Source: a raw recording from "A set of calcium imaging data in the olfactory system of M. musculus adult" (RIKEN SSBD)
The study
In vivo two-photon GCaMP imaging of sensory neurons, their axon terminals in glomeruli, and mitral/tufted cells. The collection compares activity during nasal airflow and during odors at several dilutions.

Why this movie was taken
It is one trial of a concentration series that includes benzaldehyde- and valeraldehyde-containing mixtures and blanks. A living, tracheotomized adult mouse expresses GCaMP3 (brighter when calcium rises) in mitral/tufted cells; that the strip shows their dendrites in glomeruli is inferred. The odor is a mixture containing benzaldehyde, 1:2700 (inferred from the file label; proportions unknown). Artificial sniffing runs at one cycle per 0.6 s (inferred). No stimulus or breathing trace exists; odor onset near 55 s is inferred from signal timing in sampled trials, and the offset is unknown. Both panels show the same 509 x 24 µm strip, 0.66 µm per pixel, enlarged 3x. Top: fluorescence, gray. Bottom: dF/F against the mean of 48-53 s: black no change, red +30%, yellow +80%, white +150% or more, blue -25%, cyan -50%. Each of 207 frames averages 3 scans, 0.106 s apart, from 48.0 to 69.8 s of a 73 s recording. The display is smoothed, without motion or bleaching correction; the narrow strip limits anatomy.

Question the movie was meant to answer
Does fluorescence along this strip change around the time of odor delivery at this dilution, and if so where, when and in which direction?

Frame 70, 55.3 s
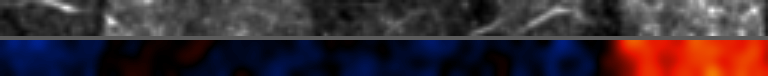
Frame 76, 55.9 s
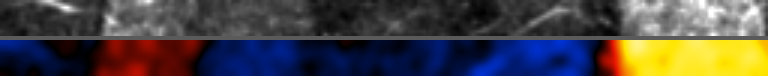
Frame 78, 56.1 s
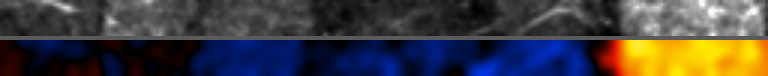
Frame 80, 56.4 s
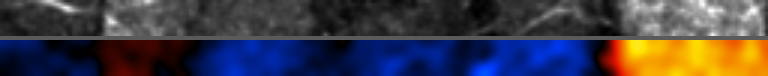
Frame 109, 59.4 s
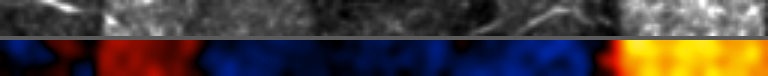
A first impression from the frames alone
Odor appears to split the glomeruli into an early and a late sniff-phase group, and the right-hand tuft may keep the early phase after its calcium response fades. Seen: before odor the territories rise nearly together (both ends high at 54.8 s). During odor, the right-hand and bright-grained tufts are high at 55.9 and 59.4 s while most other territories are low. About 0.2-0.3 s later (56.1, 59.7 s) the two tufts have fallen, while the far-left territory (mainly 59.7 s) and the neighbor (59.7 s) are raised. The notes date the right-hand tuft's phase reversal to about 62.5 s; these frames suggest its separation from the others begins at odor onset. The kymograph bands from 55.8 to 61.4 s, carried forward at roughly 0.59-0.6 s, would land near the late peak at about 69.5 s, but the period error accumulates and this is not decisive. Inference: receptor-driven odor input may arrive earlier in the sniff than airflow-driven input. The bright-grained tuft then returns to the airflow phase, while the right-hand one keeps the odor phase through residual odorant, altered inhibition or a different set of active cells. This would make the late antiphase a persistence of the odor phase rather than a new event.

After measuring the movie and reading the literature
Glomerulus flips its sniff timing after odor
In one mouse's olfactory bulb, patches that pulse together with each puff of plain air separate into early and late groups during odor, and afterwards one patch (in 3 of 3 benzaldehyde-mixture trials) and a second (in 1 of 3) pulse nearly opposite to their pre-odor timing, a second change and not leftover odor timing.

The decisive tests, a true airflow trace, sensory axon imaging in the same glomerulus and more mice, are not available, so what follows is a timing result without a tested cause.

With plain artificial sniffing, six territories along this strip of olfactory bulb brighten together once per 0.6 s, with phases spread over about 40 ms. In the blank none inverts in 62 windows each.

Odor breaks this at onset. At 1:2700 the right-hand and bright-grained tufts move earlier (-54 and -45 ms) and four other territories are later (+23 to +76 ms). The first reader's observation is correct, though the gap is smaller than the frames suggest. The same two tufts lead in 3 of 3 benzaldehyde-mixture trials, and the split widens with dose. Subtracting the pre-odor oscillation leaves odor components of nearly constant phase in three territories, so much of the widening could be a growing odor signal added to a fixed airflow signal. Response strength does not predict earliness. The weak valeraldehyde-mixture trial delays some territories without advancing the tufts.

The reader's further idea, that the right-hand tuft keeps its early phase after odor, fails in 3 of 3 trials. At 1:2700 it stays 62-79 ms early until 61.6 s, its modulation nearly vanishes, and within about one cycle it returns 233-290 ms late, near opposite phase, until the movie ends. At 1:300 it does the same; at 1:100 it returns inverted after about six silent seconds. The bright-grained tuft inverts only at 1:100. In all, 4 of 18 benzaldehyde territory-trials invert, all among the 6 strongest responses; 2 of those 6 do not, and none of 18 weaker territory-trials does. Averaging, slow trend and a simple sensor model cannot produce it.

A possible cause (inference, 40%) is that the glomerulus loses its own airflow-driven excitation for a time but still receives airflow-timed inhibition. Phasic suppression by clean-air inhalation is known in mitral and tufted cells (PMC6597857); what would be new is one glomerulus switching to it after odor. High resting calcium does not explain it: the middle territory stays raised without inverting. Residual odorant on the opposite flow phase, or a change of dominant cells, is not excluded.

Limits: one mouse, two inverting glomeruli, one trial per dilution. The likely source, Iwata et al. 2017, could not be read, and may already show this.

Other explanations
1. Persistence of the odor phase (reader). Against in 3 of 3 trials: early phase, then null or silence, then near-opposite phase. 0.02.
2. Residual odorant arriving on the opposite flow phase. For: dose dependence; F mean still raised at 1:2700 (+1.10 at 62.3-64.6 s). Against: at 1:300 F falls to about baseline at 61.6-62.2 s, then climbs to +1.09. Not tested. 0.25.
3. Different cells (mitral, tufted, possibly others) dominate after odor. Against weakly: all four F quadrants invert together. Not tested. 0.2.
4. Data processing: three-scan averaging recovered simulated lags of 0, 60, 100, 290 ms as 0, 59, 99, 290; slow trend shifts phase <=9 ms; sensor decay or saturation about 23 ms at most. Smoothing could blend adjacent territories but would reduce, not create, opposite phase. No projection was used; excerpting hides only when the inversion ends. Below 0.03 for the inversion.
5. Airflow change, motion or bleaching: most territories keep phase in the same frames; blank 0 inverted windows. Below 0.03.
6. Linear mixing of airflow- and odor-locked components: largely accounts for the onset split in B, C, D; by itself does not explain inversion after F's odor response ends.

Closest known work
Nearest opened: PMC6597857 (passages read): artificial inhalation; mitral and tufted cells can show phasic suppression linked to inhaling clean air. Same: clean airflow can lower calcium. Left as new, unless in the unread source: the same glomerulus switches from airflow-raised to airflow-lowered calcium after an odor.
PMC7378796 (passages read): mitral cells use phase advance in odor-evoked excitation (citing Fukunaga 2012); sniff locking visible in calcium. Same: odor shifts sniff phase. Differs: no post-odor inversion in passages read.
PMC12236928 (passages read): larger glomerular responses start earlier. Differs: onset latency; my phase data do not show strength predicting earliness (rho -0.29).
PMC4672005 (passages read): mitral/tufted latency and amplitude change with concentration and adaptation; no inversion in passages read.
PMC3027679 (passages read): nasal flow rate in tracheotomised rats reshapes bulb responses; no inversion in passages read.
PMC7335155 (passages read): mixture antagonism in sensory neurons.
PMC3610170 (opened, no match for phase or post-odor). PMC10957668 (one passage): mitral and tufted cells fire at different respiratory phases.
Patterson et al. 2013, odor afterimage (cited; not opened; search 14 did not return it).

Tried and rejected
Persistence of odor phase. Slow trend, sensor decay, saturation. Three-scan averaging. Duplicate frames, saturated pixels. Local bright fiber or motion (quadrants). Global airflow change (other territories, blank). Continuous drift (null then jump). My own earlier claims that strongly driven glomeruli lead and that high tonic calcium sets up inversion: not supported. Ten searches used; an eleventh was refused. Not possible: true airflow phase, unaveraged scans, axon imaging, more mice.

